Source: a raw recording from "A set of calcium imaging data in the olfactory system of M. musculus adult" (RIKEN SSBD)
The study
In vivo two-photon GCaMP imaging of sensory neurons, their axon terminals in olfactory bulb glomeruli, and mitral/tufted cells. The collection was made to compare activity during nasal airflow (natural breathing, artificial sniffing or continuous flow) and during odors at several dilutions.

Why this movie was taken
It is one trial of a series pairing guaiacol 1:1000 or acetophenone 1:100 with periodic or continuous airflow. Here the labels indicate guaiacol with continuous airflow instead of sniff pulses; the odor itself may be pulsed. The signal is thought to come from mitral/tufted dendrites in glomeruli (inferred). GCaMP (variant not recorded) brightens when calcium rises. Both panels show the same 509 x 24 µm strip, 0.66 µm per pixel. Top: fluorescence, gray. Bottom: dF/F against the mean of 47-52 s, 4 µm blur: black no change, red +30%, yellow +80%, white +150% or more, blue -25%, cyan -50%. 207 frames, 0.106 s apart, each the mean of 3 scans, cover 47.0-68.8 s of a 76 s recording. Odor onset, about 54 s, is only inferred from sampled trials of the series. Motion and bleaching are not corrected, detector offset is not subtracted, and no breathing trace exists.

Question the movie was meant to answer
Does fluorescence along the strip change around odor delivery under continuous airflow, and if so where, when and in which direction?

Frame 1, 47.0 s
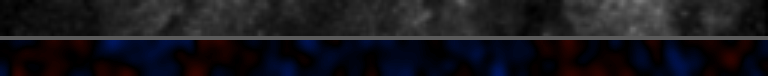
The strip crosses the glomerular layer of a mouse olfactory bulb, where axons of sensory neurons expressing the same odorant receptor converge on one glomerulus and release glutamate onto mitral and tufted cell dendrites. Periglomerular and short-axon cells inhibit those terminals and dendrites, so an odor can raise calcium in some glomeruli and lower it in others. GCaMP probably sits in the mitral/tufted dendrites here, and reports calcium entering through voltage-gated channels and NMDA receptors as the cells depolarize.

Normally each inhalation delivers odor as a pulse, and in other work airflow alone can drive sensory neurons, probably through their mechanosensitivity. Continuous flow removes that rhythm, so the trial asks how guaiacol changes glomerular output without sniff pulses.

About 7 s before the inferred odor onset, the dendrites appear to be at their ongoing baseline. Resting fluorescence forms several brighter patches, each tens of micrometres wide, separated by dimmer gaps; these are plausibly individual glomeruli, differing in indicator level, depth or tonic calcium. Departures from the baseline mean are weak, patchy and of both signs, and no glomerulus stands out as active. Photon noise, spontaneous activity or slight tissue movement could each produce them, and one frame cannot separate these.

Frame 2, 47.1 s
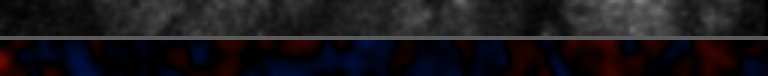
The glomeruli remain at rest, with no calcium event over this 0.1 s. The weak rises and falls have largely rearranged, and a region of slightly lowered signal toward one end of the strip has returned almost to its mean, while the resting pattern of brighter and dimmer neuropil is unchanged. GCaMP signals typically take hundreds of milliseconds to decay, so a real rise in dendritic calcium should outlast one frame and tend to fill a glomerulus, because its mitral and tufted tufts share sensory input and are electrically coupled. Most of these patches do neither, which favours photon noise over spontaneous activity.

A faint positive bias does persist over part of the brightest presumed glomerulus, but two frames cannot separate slow tonic activity from a small tissue shift. The strongest spot, at one dim end of the strip, is new and probably noise exaggerated by low resting fluorescence. This flicker sets the level an odor response must exceed and outlast.

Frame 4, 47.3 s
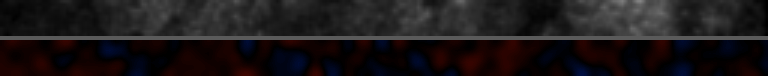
The glomeruli are still at baseline, and none holds a change in dendritic calcium. A stretch of neuropil roughly 60 µm wide, about the size of a glomerulus, dims by about 6% at 47.2 s and is back at or just above its mean a frame later. A pause in sensory input or inhibition from periglomerular cells could lower calcium over such an area, but recovery within about 0.1 s would need a fast GCaMP variant. The other territories do not dim with it and the tissue does not shift sideways measurably, so whole-tissue movement gains no support; a local focus change or noise remains possible. Filling a glomerulus is therefore not enough to mark a response; the change must also last.

The faint positive bias I noted in the brightest presumed glomerulus has broken up into mixed signs, which weakens the case for tonic activity there, and the strong spot at the dim end has faded, as noise would. Much of the strip now sits marginally above its mean, too weak and widespread to assign to particular glomeruli.

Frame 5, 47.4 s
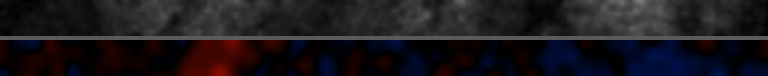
One presumed glomerulus now shows the first change that looks like dendritic calcium entry. Over one frame, a stretch of neuropil about 50 µm wide rises together, by roughly 10% on average and up to about 17% locally, across the full height of the strip, and its resting-fluorescence patch also brightens slightly. The rise is stronger and more coherent than most of the earlier flicker, and its edges roughly follow the patch, as expected if coupled mitral and tufted tufts depolarized together. This is the territory that dipped at 47.2 s, so it seems to fluctuate on its own. Coming well before the inferred odor onset, the rise would probably be spontaneous: external tufted cells burst without odor in other work, and airflow could also drive sensory input.

The brightest presumed glomerulus dims by only about 3% at the same time, too little to show inhibition. The tissue does not shift sideways measurably in either place, but a small focus change remains possible. If calcium did enter, the rise should persist and decay over the next frames unless the indicator is fast.

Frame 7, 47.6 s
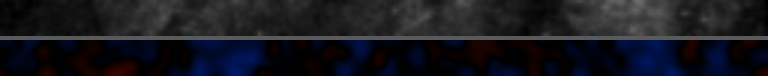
The glomerulus that seemed to take up calcium at 47.4 s did not hold it: its signal is at its mean one frame later and about 5% below it by 47.6 s. A rise of roughly 10% that ends within 0.1-0.2 s could be a brief spontaneous depolarization only if this GCaMP is a fast variant; a slower one would have stayed bright for several frames. The neuropil does not shift sideways by more than about 0.3 µm, and the two fluctuating territories do not change in step, so nothing here favours movement of the whole tissue. A local focus change remains possible, and the cause stays open.

The weak dimming in the brightest presumed glomerulus has lasted about 0.2-0.3 s, at roughly 3-6% on average and concentrated in about 40 µm. Its dendrites could be losing tonic calcium, through periglomerular inhibition or a lull in sensory input, and GCaMP could follow at this pace. The drop is small. Elsewhere the glomeruli remain at baseline.

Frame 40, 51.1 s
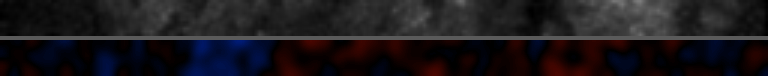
The glomeruli are still at rest 3.5 s later, about 3 s before the inferred odor onset. The resting pattern of neuropil is unchanged and no glomerulus has settled at a new calcium level, so continuous airflow alone is driving no sustained change here.

The brightest presumed glomerulus, which was dim at 47.6 s, swings by about 5-10% either way: it stays raised from 50.0 to 50.6 s, dips at 50.8 s, rises again at 51.0 s and is now mixed. That weakens my suggestion of a lasting loss of tonic calcium. The territory that flickered at 47.4 s is raised again for about 0.4 s around 48.1 s, slightly raised at 50.4-50.8 s and low by 51.1 s. The two do not stay in step.

Each swing fills its own glomerulus evenly and stops at its edges, while mid-strip neuropil stays nearly steady, and none tracks a sideways shift of the tissue. Spontaneous depolarization of coupled tufts, glomerulus by glomerulus, therefore fits best; in the anesthetized rat, sensory neuron firing has been examined as a source of spontaneous bulb activity (PMC3166066). A focus shift that affects one glomerulus at a time is not excluded.

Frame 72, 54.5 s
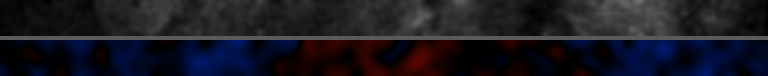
The glomeruli show no sustained odor response by 54.5 s, about half a second after the inferred onset. Odor may not yet have reached the receptors, or guaiacol may drive these glomeruli only weakly. Through 53.9 s no territory clearly follows the 0.6 s sniff period, whereas several swing by up to nearly 20% either way with each sniff in this series' periodic-airflow trials. The flow here is thus effectively steady, with no sign of a residual breathing rhythm at that period.

The brightest presumed glomerulus sits below its mean at 53.9-54.1 s, rises by about 5-9% across roughly 80 µm at 54.2-54.3 s, then is mixed at 54.4 s and low again by 54.5 s. Its extent suits a brief dendritic depolarization, but swings of this size came before odor too, so it is probably spontaneous.

Neuropil midway along the strip is slightly raised from 54.3 s, most steadily at a bright streak, perhaps a dendrite bundle or process, which holds 7-9% up. That exceeds its usual flicker of about 2%, so a little calcium may be entering early, but a slight shift of such a sharp structure would look alike. The presumed glomerulus that was low at 51.1 s is low again, without a clear new fall to suggest odor-evoked inhibition.

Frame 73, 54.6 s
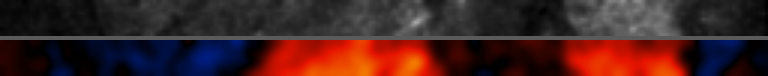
Mitral and tufted dendrites in at least two glomerular territories now appear to take up calcium together, the first change that looks like an odor response. Between 54.5 and 54.6 s, the brightest presumed glomerulus goes from slightly low to roughly 30% above its mean across about 80 µm. Neuropil midway along the strip rises by about 25-45%, over roughly 105 µm at more than 20%, with weaker margins beyond; this may be one large glomerulus or two neighbours. Both also brighten in raw fluorescence.

The neuropil between them stays near baseline and the rise stops at the resting patch's edges, which is hard to explain by tissue movement. The shared onset suggests common sensory input, probably guaiacol reaching its receptors, with glutamate then driving a dendritic burst. The rise still has to last.

The weak mid-strip rise since 54.3 s may have been its beginning. Other neuropil stays low as before, so new lateral inhibition is not shown.

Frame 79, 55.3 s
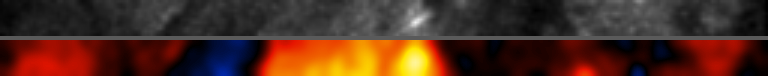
Guaiacol input probably drives a strong, synchronous burst in the mitral and tufted dendrites of both responding territories. Calcium climbs from the 54.6 s rise to more than double the resting signal at 54.7 s and peaks around 54.8 s, with both glomerular edges staying sharp and fixed, which movement would not produce. Glutamate release onto electrically coupled tufts could explain the shared onset.

The signal then falls by roughly half within 0.2-0.3 s, so this GCaMP clears fast enough for the brief pre-odor swings to have been real activity. The brightest glomerulus returns almost to its mean by 55.3 s, while mid-strip neuropil, lowest at 55.2 s, is rising again to roughly 50-90%, most at the streak, perhaps toward a second burst.

Other territories respond differently. An outer flanking patch, about 45 µm wide and separated from the mid-strip territory by a near-silent glomerulus, falls to about 20% below its mean by 55.0 s, then overshoots to about 8% above by 55.3 s. The dim neuropil at that end of the strip and the patch beyond the brightest glomerulus rise only as the burst ends, both to about 20%. The outer patch could be inhibited and then released, or its sensory input could fall and return; later excitation alone could explain the other two. No sideways tissue shift accompanies these changes.

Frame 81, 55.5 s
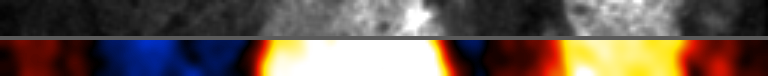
Both territories fire a second burst, 0.6-0.7 s after the first, so their mitral and tufted dendrites are being driven repeatedly. The mid-strip neuropil, already rising at 55.3 s, jumps to about 135-150% or more by 55.4 s and holds there. The brightest glomerulus goes from near its mean to roughly 70% in one frame and reaches about 110% by 55.5 s, less than in the first burst. Their separation at 55.3 s was therefore mainly a lag, perhaps because stronger guaiacol input brings the mid-strip tufts to threshold sooner.

The neuropil fills within unmoved edges, as expected if the coupled tufts of each glomerulus fire together. Continuous flow has not abolished phasic output. In this series' other continuous-flow trials, with either odor, the first two bursts fall within 0.2 s of these recording times, so externally pulsed odor is the likeliest pacemaker; external tufted cell bursting could still sharpen it.

The outer flanking patch dims again, to about 11% below its mean, and the far end fades as the burst grows, so both again run roughly opposite to the responding territories. The glomerulus between them and the mid-strip stays about 5% low without following the burst. Alternating input, or lateral inhibition with release, would fit; the tissue shows no matching shift.

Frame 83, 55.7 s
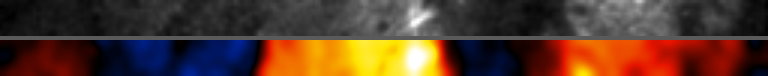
The second burst is ending in both territories, so calcium is leaving the mitral and tufted dendrites faster than it enters. Little falls in the brightest glomerulus until 55.6 s, then it halves in one frame, from roughly 80% to 40-50%. Mid-strip neuropil begins falling by 55.6 s and reaches about 50-90%. The shared, abrupt drop suggests that glutamate drive stopped and pumps took over, perhaps helped by periglomerular feedback inhibition.

The mid-strip territory does not fall evenly: the streak stays above +150% while neuropil at the opposite end drops most. A thick dendrite would clear calcium slowly, but the streak may also have peaked higher, beyond the display limit. The gradient could equally mean two neighbouring glomeruli.

The flanking dimming deepens slightly at 55.6 s, after the peak, then weakens in its outer part; a weaker dip widens between the territories. Lateral inhibition would lag this way, though movement remains possible.

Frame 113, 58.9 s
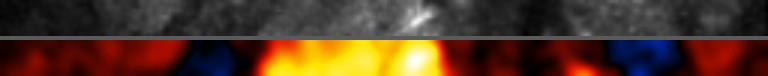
The mitral and tufted dendrites of both territories are still bursting about 4 s after the inferred onset, at a steady interval of about 0.6 s, but only one of them adapts. Peak calcium in the brightest glomerulus falls from about 93% at 56.1 s to 67% by 58.6 s, less than half its first burst, while mid-strip bursts stay near or above 140%. Adaptation of the receptors feeding that glomerulus, or growing inhibition there, could do this; in other work glutamate input to some glomeruli adapts over successive odor inhalations while others do not (PMC8059884). Mid-strip peaks come 0.07-0.1 s earlier in each burst, which fits earlier recruitment by stronger input.

Between bursts, mid-strip calcium stays about 30-40% up, highest at the streak, suggesting tonic drive or incomplete clearance. The brightest glomerulus returns to its mean or dips a few percent below it.

The outer flanking patch keeps alternating with the bursts, at first 10% below its mean during them, later only 3-5%, and by 58 s about 15% above it between them; the far end also peaks between bursts. The patch beyond the brightest glomerulus holds 15-25% up, a sustained response with little burst modulation, and the glomerulus beside the mid-strip stays about 5% low. These reproducible, territory-specific patterns occur without matching tissue shifts. Late sensory input or inhibition with release could set the opposite phase.

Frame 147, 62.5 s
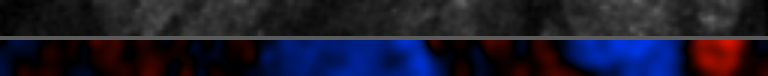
The guaiacol burst rhythm has stopped after three more bursts, the last at 60.2-60.3 s, and mitral and tufted dendrites in both responding territories now hold less calcium than before odor. The brightest glomerulus falls below its mean by 60.7 s and is lowest, about 25% down, at 60.9-61.0 s, then stays roughly 13-19% down. The mid-strip neuropil sinks more slowly, crossing its mean near 60.9 s and settling about 10% below it, with the streak clearing last. Odor has probably ended, although its offset is not marked.

The undershoot closely matches the territories that burst, arguing against uniform bleaching. Reduced sensory input after receptor adaptation, lingering periglomerular inhibition or calcium-activated potassium current could each suppress tonic calcium; a lasting focus shift remains possible.

Two other territories outlast the odor. The patch beyond the brightest glomerulus, already about 18% up at 58.9 s, reaches 25-28% around 61 s and is still 15-20% up, so its sustained response is prolonged rather than newly begun. The outer flanking patch stops alternating and holds about 15% up from 60.7 to 61.0 s, then fades almost to baseline by 62.5 s. Release from inhibition or slow offset of a late, weak excitation could explain it, but its return to baseline is not immediate when bursting ends.

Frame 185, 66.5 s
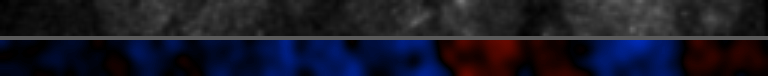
Both responding territories remain quiet after the odor, but their dendrites recover unequally. The brightest glomerulus has regained most of its lost calcium, from about 15% below its mean to an average near 5% below, close to its level just before odor, and it swings from a few percent above to about 8% below within 0.2 s. The mid-strip territory, which burst more strongly and without adapting, stays about 11% low until 65 s and is only beginning to recover. The most strongly driven tufts may recover slowest, through lingering inhibition, reduced input or potassium current. Weak darkening of the outer flanking patch, by 2-4%, suggests bleaching or drift also contributes.

Neuropil about 50 µm wide, between the two and bordering the mid-strip territory, rises to about 15% at 66.2 s, then fades without returning fully to baseline by 66.5 s. It is probably a small separate glomerulus, since its sharp edge follows its resting patch. The rise is brief and far weaker than an odor burst, so spontaneous activity fits best, though a focus shift could explain it.

The patch beyond the brightest glomerulus has declined to about 5%, as a response that outlasted the odor would while calcium returns to rest.

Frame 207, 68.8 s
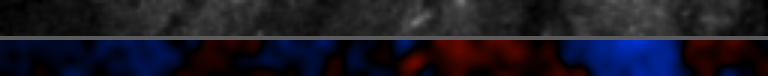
Neither responding territory bursts again, so the guaiacol response is over, but weak swings continue. The brightest glomerulus, about 12% low at 68.2-68.3 s, returns to its mean at 68.5-68.6 s and is about 12% low again by 68.8 s; it fluctuates, much as before odor, around a level about 6-7% below its mean. The mid-strip tufts keep recovering and are now only about 5% low, the streak being back at rest.

The glomerulus beside the mid-strip territory rises by about 6% at 68.2 s and again at 68.7 s, only loosely opposite to the brightest glomerulus. This is the territory that stayed slightly low throughout the odor, not the outer flanking patch that alternated with the bursts, and that outer patch now sits steadily about 5% low. Its swings therefore say little about the burst-linked dimming. Neither the tissue here nor the streak shifts sideways measurably in step with these swings, so spontaneous glomerular activity is likelier than breathing movement, with focus changes not excluded.

Guaiacol under continuous flow thus probably evoked repeated calcium rises in two territories, opposite-phase or sustained weaker changes in three others, then a modest undershoot; lateral inhibition remains unproven.

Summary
Sensory axons carrying one receptor type converge on a glomerulus and excite coupled mitral and tufted dendrites, while local interneurons restrain them. From 47.0 to about 54 s these dendrites, the probable source of the GCaMP signal, showed only weak, glomerulus-specific fluctuations under continuous airflow, with no 0.6 s rhythm. From about 54.6 s, guaiacol probably drove two territories, the brightest glomerulus and a larger mid-strip region that may be two glomeruli. Calcium rose together within sharp, fixed edges, suggesting shared input to coupled tufts. Ten bursts followed, about 0.6 s apart, the last at 60.2-60.3 s. Mid-strip bursts declined little and left calcium 25-45% up between them; those of the brightest glomerulus adapted from about 145% to 58% and returned near its mean between bursts. An outer flanking patch and the far end of the strip alternated with the bursts, and a patch beyond the brightest glomerulus stayed 15-25% up. Afterwards both burst territories fell below rest, the brightest to about -25% at 61 s, the mid-strip to about -11%, and mostly recovered by 67-68 s. The flanking and sustained patches stayed raised for seconds after the last burst.

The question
Yes, fluorescence changes under continuous airflow. Two territories rise together at 54.6 s, exceed double rest at 54.7-54.8 s and burst until about 60.3 s, then undershoot. Directions differ elsewhere: the outer flank falls about 20% during the first burst, then rises between later bursts and holds about +15% at 60.7-61.0 s; the far end and the patch beyond the brightest glomerulus rise from about 55.2 s; the glomerulus beside the mid-strip stays about 5% low, little below its level just before odor. A second guaiacol trial repeats these patterns, so chance or movement is an unlikely cause, and sideways shifts are too small to explain them. Odor timing is still inferred and there is no odor-free control. The display stops at +150%, so true dF/F at the streak peaks is not shown.

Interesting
1. Bursting persists under continuous flow, at about 0.6 s. All four continuous trials examined, two with each odor, give ten mid-strip bursts at nearly the same recording times, and none shows this rhythm before odor, so externally pulsed odor is the likeliest source; residual breathing is unlikely and intrinsic external tufted cell bursting is not needed. Odor concentration at the nose was not recorded. Measure it, and deliver unpulsed odor to see whether the rhythm disappears.

2. The two burst territories code the same pulses differently: the brightest glomerulus adapts by more than half and lags the mid-strip by 0.05-0.1 s after the first burst, while the mid-strip barely adapts. Both features are secure here, and the replicate also shows them. In other work glutamate input itself adapts in some glomeruli (PMC8059884), and habituation after prolonged odor arises mainly in sensory neurons (PMC4585128). Image sensory terminals over several guaiacol dilutions; if input explains the difference, terminals should adapt and lag alike.

3. The outer flank, far end and patch beyond the brightest glomerulus follow each sniff before odor in periodic-airflow trials, so they are probably airflow-driven. Their alternation or sustained rise here could reflect lateral inhibition and release, late odor input, or small flow changes made by the odor pulses. In other work, suppressed mitral/tufted calcium nearly always accompanies reduced glutamate input (PMC8059884), so inhibition should not be assumed. Pulse clean air under continuous flow, image glutamate, and block GABA receptors to separate these.

